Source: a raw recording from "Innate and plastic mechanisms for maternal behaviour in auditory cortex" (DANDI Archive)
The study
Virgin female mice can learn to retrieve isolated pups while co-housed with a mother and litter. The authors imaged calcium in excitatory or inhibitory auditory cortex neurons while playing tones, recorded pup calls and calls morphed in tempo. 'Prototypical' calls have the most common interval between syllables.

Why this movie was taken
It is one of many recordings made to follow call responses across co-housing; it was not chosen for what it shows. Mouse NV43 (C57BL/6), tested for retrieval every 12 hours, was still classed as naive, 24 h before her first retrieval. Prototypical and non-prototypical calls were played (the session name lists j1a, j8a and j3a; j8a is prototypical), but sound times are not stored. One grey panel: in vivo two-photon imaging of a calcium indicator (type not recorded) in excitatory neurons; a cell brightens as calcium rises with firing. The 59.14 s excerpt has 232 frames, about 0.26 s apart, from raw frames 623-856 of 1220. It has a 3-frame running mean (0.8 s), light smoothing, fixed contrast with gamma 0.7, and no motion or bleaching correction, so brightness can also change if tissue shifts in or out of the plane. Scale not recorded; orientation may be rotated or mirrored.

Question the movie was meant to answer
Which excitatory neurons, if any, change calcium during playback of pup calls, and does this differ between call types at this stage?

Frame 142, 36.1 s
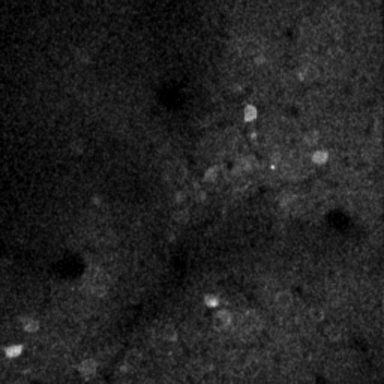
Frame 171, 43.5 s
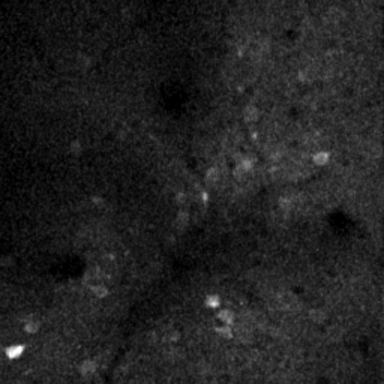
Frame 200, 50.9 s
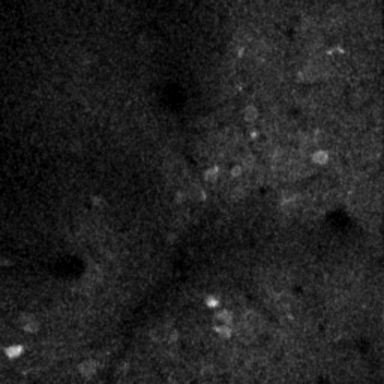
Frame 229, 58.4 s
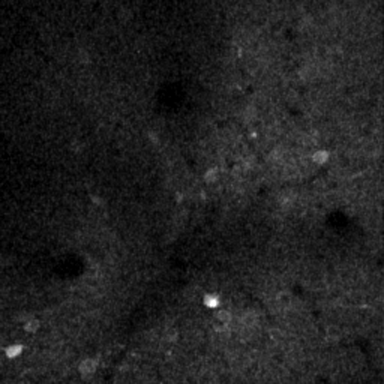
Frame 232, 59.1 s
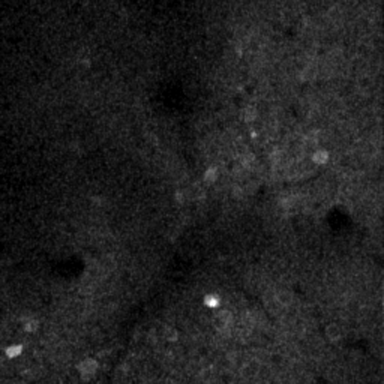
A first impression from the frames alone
Two neighbours of one neuron may alternate on a shared cadence of about 3.3 s. The cell against the other side peaks near 44.0, 47.3 and 50.6 s and is visible again at 57.3 s. The compact neighbour peaks near 45.5, 48.6, about 51.5, 55.2 and after 58 s. Successive peaks are roughly 3 to 3.7 s apart in both, and the neighbour is dim when the other cell is bright at 47.1 and 57.3 s. The saturated soma between them stays a faint ring. The notes record separate bouts and one trough-to-peak match, but no cadence. Regular sound playback, with each cell following a different sound or phase, could produce this. So could mutual inhibition through interneurons, or intrinsic bursting. If it reflects playback, it offers a way to recover the missing sound times. The alternation is imperfect: both cells are bright near 50.7 s and both were bright near 25 s, and at 54 s the expected peak of the other-side cell is not obvious.

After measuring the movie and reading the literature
No real turn-taking between two neighbouring brain cells
In a mouse's hearing cortex one nerve cell brightened five times about 3.3 seconds apart at the end of the clip, but its neighbour did not reliably keep that beat or take turns with it, and runs this regular turned up in other cells too.

Two excitatory neurons flank a very bright neuron in the auditory cortex of a still-naive virgin mouse. The first reader thought they took turns on a shared beat of about 3.3 s. The test that would settle a sound-driven beat, comparison with playback times, cannot be run. The tests that could be run go against turn-taking.

The second cell's last four intervals are 3.54, 3.21, 4.52 and 1.86 s, with no significant period. One of its five late events coincides with its neighbour at 55.3 s, which the first reader missed. The correlation between the cells there is -0.11, reached in 40% of circular shifts, and it is positive earlier (+0.32). Equally negative values occur in 39-48% of nearby pair-windows across five movies. In the other recording of the same field, neither cell shows the cadence and they do not oppose each other, though only prototypical calls were played there.

What is seen is a regular run in one of the two cells: five intervals of 3.05-3.40 s, in one of six windows. The transients are two- to threefold, far above resting rings. The spectral test gives p about 0.004, or about 0.02 after correcting for windows. But the run was selected after viewing, and under a common pipeline four of the other 63 sites in the movie had a more regular five-interval run. A tighter hand-drawn mask makes this cell look more exceptional (CV 0.048).

Some evidence favours pacing. The cell's earlier, held-out onsets lean towards the same period (p=0.003 and 0.021 in two tests, 0.093 and 0.20 in two others), and the lagged correlation of the pair is high (0.66-0.68), matched by 2-10% of mismatched windows. Image shifts also carry some of this cadence, so behaviour is as good a candidate as sound. Playback every 3.3 s looks less likely because in a later session of the same mouse one site rose six times out of six about 10.2 s apart, and neither cell here locks to that interval. That session used other calls, so this is indirect.

Averaging three frames cannot by itself create the beat, but a short excerpt with about five events per cell can make chance order look like alternation. Mutual inhibition is untested directly and has no support. Independent, irregular firing of neighbours is the best account, and differing neighbours are well known in auditory cortex (PMC7269667). The source paper's text could not be opened.

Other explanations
(1) Regular playback, each cell following a different sound: about 7%. The decisive test needs the stimulus log, which is not available. Indirect test against: in rec_15981045 (same mouse, pitch-shifted calls) a site at (x233,y131) rises 6 of 6 times at 10.09-10.44 s intervals, so that protocol probably repeats every 40 frames (10.24 s; inferred). Lengths 1220, 980 and 2020 frames fit whole 40-frame blocks plus 20 (inferred). A and B show no significant locking at 10.24 or 5.12 s, and 10.24/3=3.41 s fits A's late onsets worse (residual 0.21 against 0.08 s). This movie's protocol may differ. For: A's held-out lean; a site H (x205,y195) rises at 43.5, 46.9 and 53.3 s near B's grid (3 events, picked afterwards), but H's early onsets do not fit (p=0.74); population fold at 12.9 frames p=0.034 uncorrected.
(2) Behavioural or arousal pacing, or slight movement: about 8%. Image shifts share some cadence and motion plus ring regressors take 44-48% of window variance. Against simple movement: large soma changes, quiet rings and vessels, residual A autocorrelation 0.24.
(3) Intrinsic rhythm of A: about 4%; absent elsewhere.
(4) Mutual inhibition: about 1%; no reliable negative relation.
(5) Light spill from the saturated soma: under 1%, since it is nearly flat late.

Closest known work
Nearest opened: PMC7269667 (passages), neighbouring auditory cortex neurons with different frequency preferences. Same: neighbours need not respond together. Different: tone tuning, no seconds-scale cadence. Nothing established here is left as new.
PMC2214813 (passages): responsive cells very near unresponsive ones in awake rat auditory cortex; electrophysiology, no alternation.
PMC5830453 (passages): pup-call responses differ between tagged neurons and neighbours; loose-patch recording.
PMC7893178 (abstract passage): neighbours often highly synchronous, the opposite relation.
PMC8387235 (passages): same lab, pup-call playback; passages seen give no repetition interval.
PMC7459331 (passages): burst firing to trained sounds, no seconds-scale rhythm.
PMC10749876 (passages): sound-context effects, no alternation.
PMC10070758 (not opened, abstract): about 0.4 Hz rhythms in awake rat prefrontal cortex and hippocampus; other areas and signal.

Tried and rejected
Not supported: cadence in B; anti-phase by circular shift; label switching; repeat in the sister recording. Simple movement as the source of the transients was rejected by registration, aperture, ring and vessel checks.
Other measurements, uncorrected: field-wide folds gave scattered p values (main 12.9 frames 0.034, 80 frames 0.014; rec_15981028 10 frames 0.006, 16 frames 0.008, 15 frames 0.044; rec_15980707 10 frames 0.004, 80 frames 0.028), with no consistent period. Band power near 3.3 s was nominally significant for D 0.046 and E 0.032 in main, C 0.010 and G 0.026 in rec_15981028, from cells with few events. The 45-site screen gave 4 of 225 main windows at p<0.01, none near 3.3 s; A was missing from that list, but was detected when run explicitly and is in the later 64-site comparison. A check failed on memory.
Processing: a 3-frame mean and light smoothing broaden events and can merge close ones, but do not by themselves create a 13-frame period; clipping at white mainly affects C and D. Choosing this excerpt and its last quarter leaves few cycles and can favour an apparent rhythm. Unsmoothed traces and the other 986-988 raw frames were not available.

